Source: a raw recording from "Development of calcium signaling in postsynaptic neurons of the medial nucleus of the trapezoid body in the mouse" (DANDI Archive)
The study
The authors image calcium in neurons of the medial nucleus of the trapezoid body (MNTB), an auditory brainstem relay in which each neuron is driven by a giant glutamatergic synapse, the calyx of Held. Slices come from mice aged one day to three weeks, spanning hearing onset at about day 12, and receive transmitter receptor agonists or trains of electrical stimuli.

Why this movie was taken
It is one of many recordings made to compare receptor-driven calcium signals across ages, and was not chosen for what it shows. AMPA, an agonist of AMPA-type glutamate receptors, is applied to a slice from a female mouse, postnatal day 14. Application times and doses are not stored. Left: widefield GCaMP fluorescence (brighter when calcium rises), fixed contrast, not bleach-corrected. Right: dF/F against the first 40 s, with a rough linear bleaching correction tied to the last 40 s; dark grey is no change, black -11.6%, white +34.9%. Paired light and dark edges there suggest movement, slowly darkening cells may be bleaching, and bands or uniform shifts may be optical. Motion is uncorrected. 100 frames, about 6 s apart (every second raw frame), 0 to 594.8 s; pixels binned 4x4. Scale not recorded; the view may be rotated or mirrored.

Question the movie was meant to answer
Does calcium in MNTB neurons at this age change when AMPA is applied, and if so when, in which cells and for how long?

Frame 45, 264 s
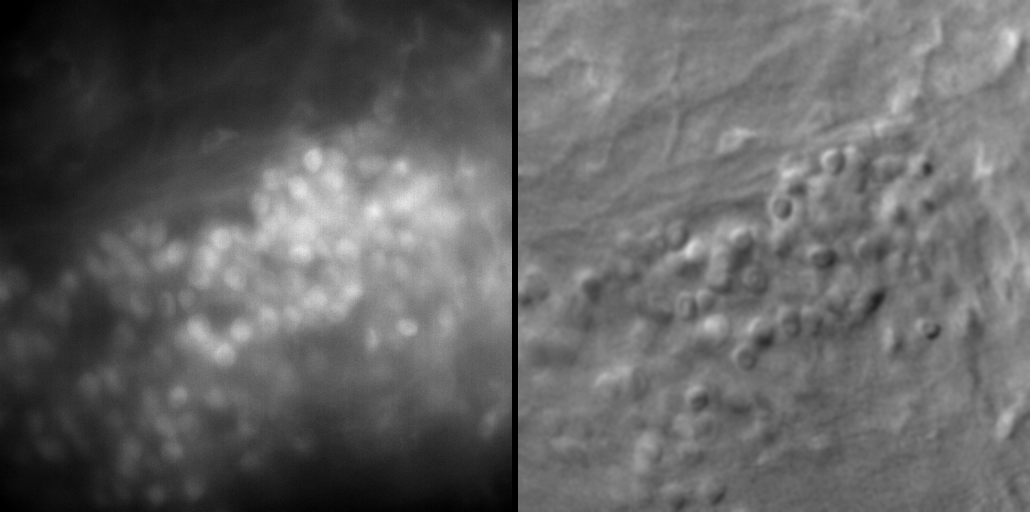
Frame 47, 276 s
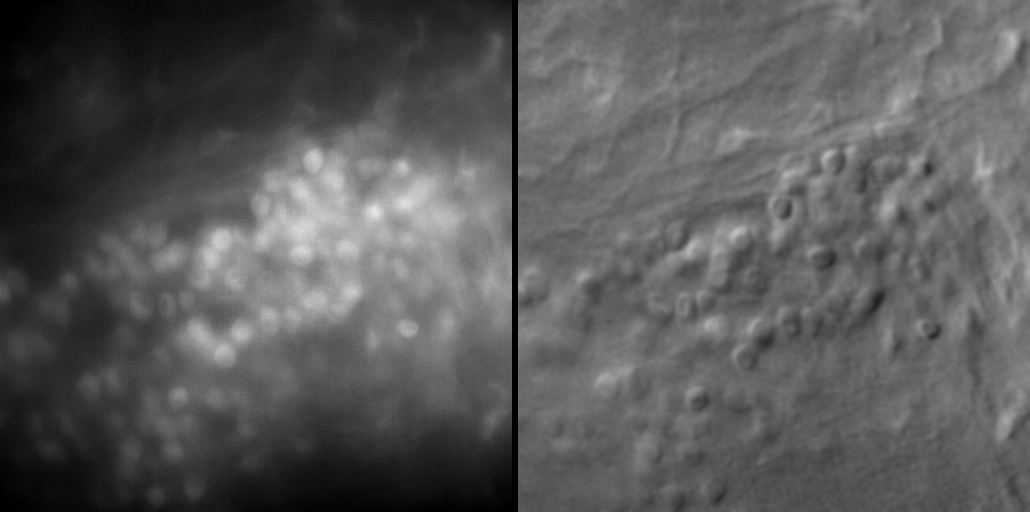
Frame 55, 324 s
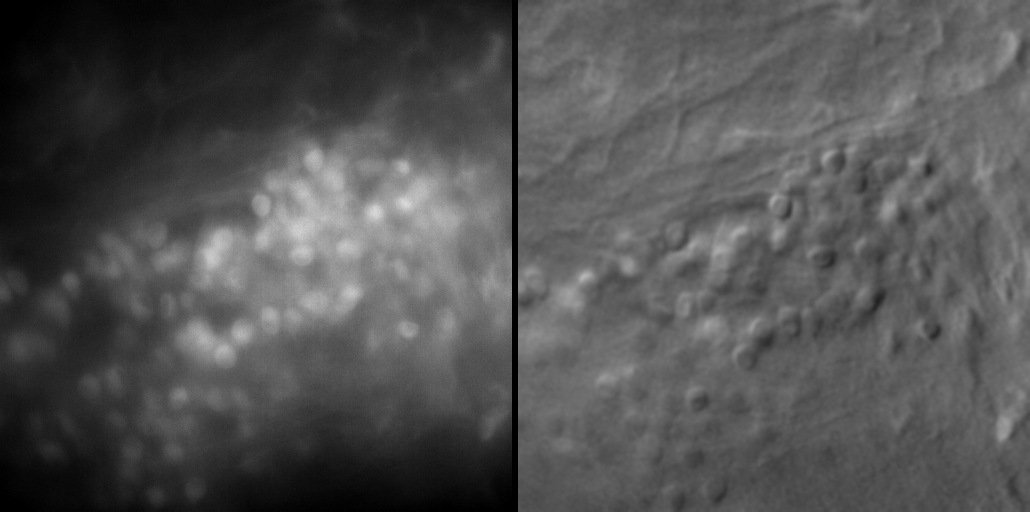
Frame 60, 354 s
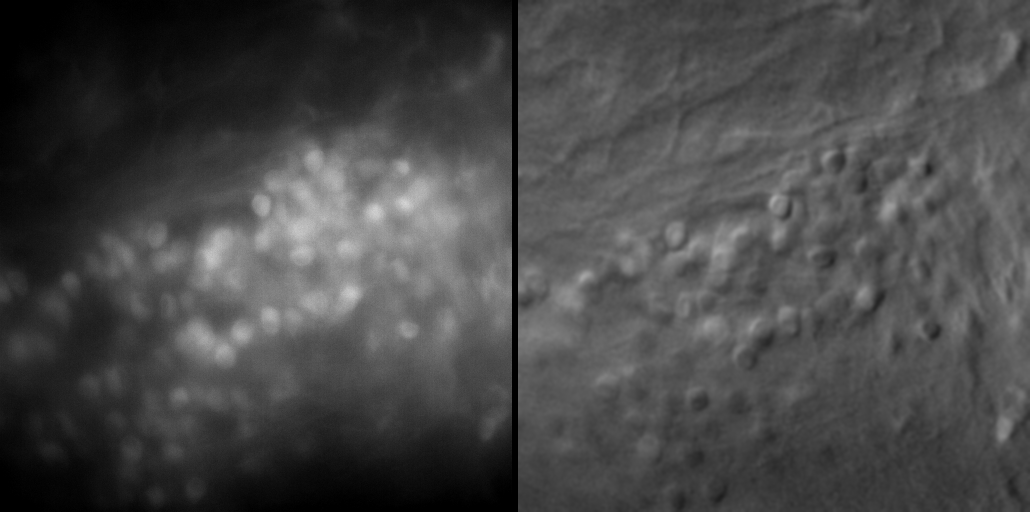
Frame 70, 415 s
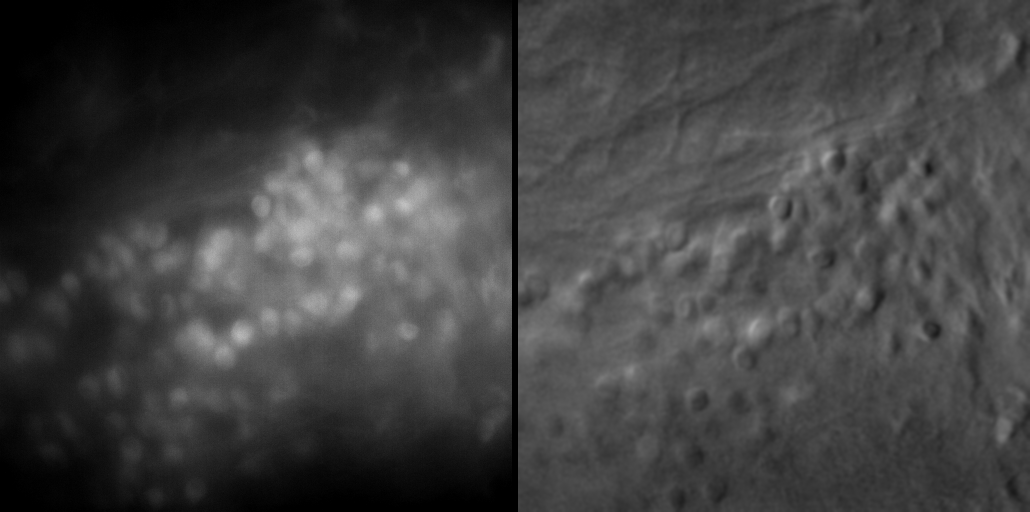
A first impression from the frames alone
Neurons take on calcium one by one after the shared response has ebbed. Seen: the shared signal has mostly fallen by 288 s, yet somata then fill at about 294-306 s (sparser end), 318-342 s (upper margin, including the rimmed cell), 336-348 s (lower edge) and 385-415 s (a neighbouring lower-edge cell). They do so with little displacement, and each later fades. A simple agonist effect should be largest while the drug is present. Inference: delayed excitation could come from recovery of receptors from desensitisation as the drug falls, recovery of sodium channels from depolarisation block, rebound release from neighbours, or slow calcium release. Recovery from desensitisation or block is attractive because firing would return during washout, but the movie cannot show it.

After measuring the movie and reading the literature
Neurons brighten again at staggered times after AMPA
In one brain slice, after a glutamate-like drug had made the whole group of hearing-related neurons brighten and that glow had mostly faded, 22 of 90 measured cells brightened briefly again at scattered times over the next two and a half minutes; why is not known.

What the movie cannot show comes first: no drug times, no drug-free recording, no voltage and no blockers, so neither the cause nor the word 'washout' can be tested. Two of the three P14 AMPA slices, including this one as the exception, lack the effect.

In this slice AMPA brightens the whole MNTB, peaking at 240 s and falling below 35% of peak by 282 s. After that, 22 of 90 registered somata show a separate transient against their own surround, 14 of them larger than 2.5%. The cells named by the first reader are all there: 306-324 s at the sparse end, 342 s for the rimmed cell, 348 and 415 s at the lower edge. Others lie inside the cluster, and the 22 cells share 17 peak frames, so they are staggered rather than strictly successive.

The large events are not movement. Difference images are soma-shaped and single-signed in 22 of 22, the field shifts 0.2 px or less during most onsets, and near neighbours peak up to 126 s apart. The same test before the drug finds 1 of 90, in a shorter window. Limits: some local flow reaches several pixels, sharpness creeps up, and several plotted cells show a plateau rather than a raw rise, so the smallest bumps are less secure. The movie keeps every second raw frame, 4x4 binned, 8-bit and in one widefield plane. That cannot create single-cell bumps at different times, but out-of-focus light dilutes them, and 6 s sampling cannot tell spiking from slow release.

Repetition is patchy: clear in 1 of 5 other movies (AMPA P7, 12 of 96), doubtful in another (2 of 60), and 1 of 46 and 1 of 51 in the other P14 AMPA slices; NMDA on the same animal had 3 of 106 single-signed, none large. In the P7 slice the events begin about 145 s after its brief shared response, which counts against prompt recovery.

Recovered excitability is the leading inference, at about 40%. A rebound as agonist falls is known at another giant synapse, but within about a second, and the source paper says MNTB desensitisation is absent by P16-18. Delayed network or store release and reversible stress remain serious; this slice moved and blurred under saturating AMPA.

The source paper averages 8-12 cells and, in the passages read, describes no late events; its single-cell plot was unavailable. My searches found no report in MNTB. The staggered transients are well supported in this slice; their cause and generality are not.

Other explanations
1. Delayed store release, mGluR/network drive, or transmitter or potassium from neighbours: fits stagger and the long P7 delay; no blocker test; no clear spread found. About 25%.
2. Reversible stress after saturating AMPA: this slice moved several pixels and lost sharpness during the response, and two P14 AMPA slices lack the events. Against: events fade in about a minute. About 20%.
3. Spontaneous activity unrelated to AMPA: 1 of 90 before the drug, but that window is shorter and no drug-free movie exists. About 8%.
4. Motion, axial shift or ring subtraction: unlikely for the large events (single-signed, neighbours out of step, raw rises); could account for some of the 8 bumps between 1.5 and 2.5%. About 4% for the finding as a whole.
5. Recovery from acid quenching of the indicator: should return to, not overshoot and fall from, pre-drug level. About 3%.

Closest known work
Nearest: PMC5074806 (opened, passages): unipolar brush cells, at a giant cerebellar synapse, show a rebound AMPA current when input stops, reduced by cyclothiazide. Same: a second excitation as agonist falls. Differs: sub-second to second scale, synaptic glutamate, current. Left as new here: staggered single-cell calcium transients in MNTB minutes into an AMPA recording; the mechanism link is only an analogy.
PMC13679670 (opened, source): same data; averaged peak and area only.
PMC5554777 (opened, passages): AMPA receptors with TARP gamma-2 have biphasic steady-state glutamate curves; recombinant, not AMPA, not neurons.
PMC12839610 (opened, passages): hippocampal neurons rise non-simultaneously to domoic acid, up to 80 s delay; agonist present, not after.
PMC10034194 (opened, passages): immature cortical neurons regain firing during transient repolarisation after anoxic depolarisation; voltage, ischaemia.
PMC4138490 (abstract only): late-onset responses in unipolar brush cells.

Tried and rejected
Gamma: three decodings tested; exponent 1/1.2 fitted best. Flow itself was computed on the earlier decoding, then applied to the corrected one. Ordered wave: not supported, weak y order not excluded. Late cells being those silent early: not supported. Movement, clipping and bleaching as sole cause: rejected for the large events. A check returned nothing and was rerun; a check failed and was rerun as a check. Not run, no calls left: raw-disc rise count for all 22 cells. Cannot be run here: drug-free control, voltage, receptor blockers, drug times, axial focus.

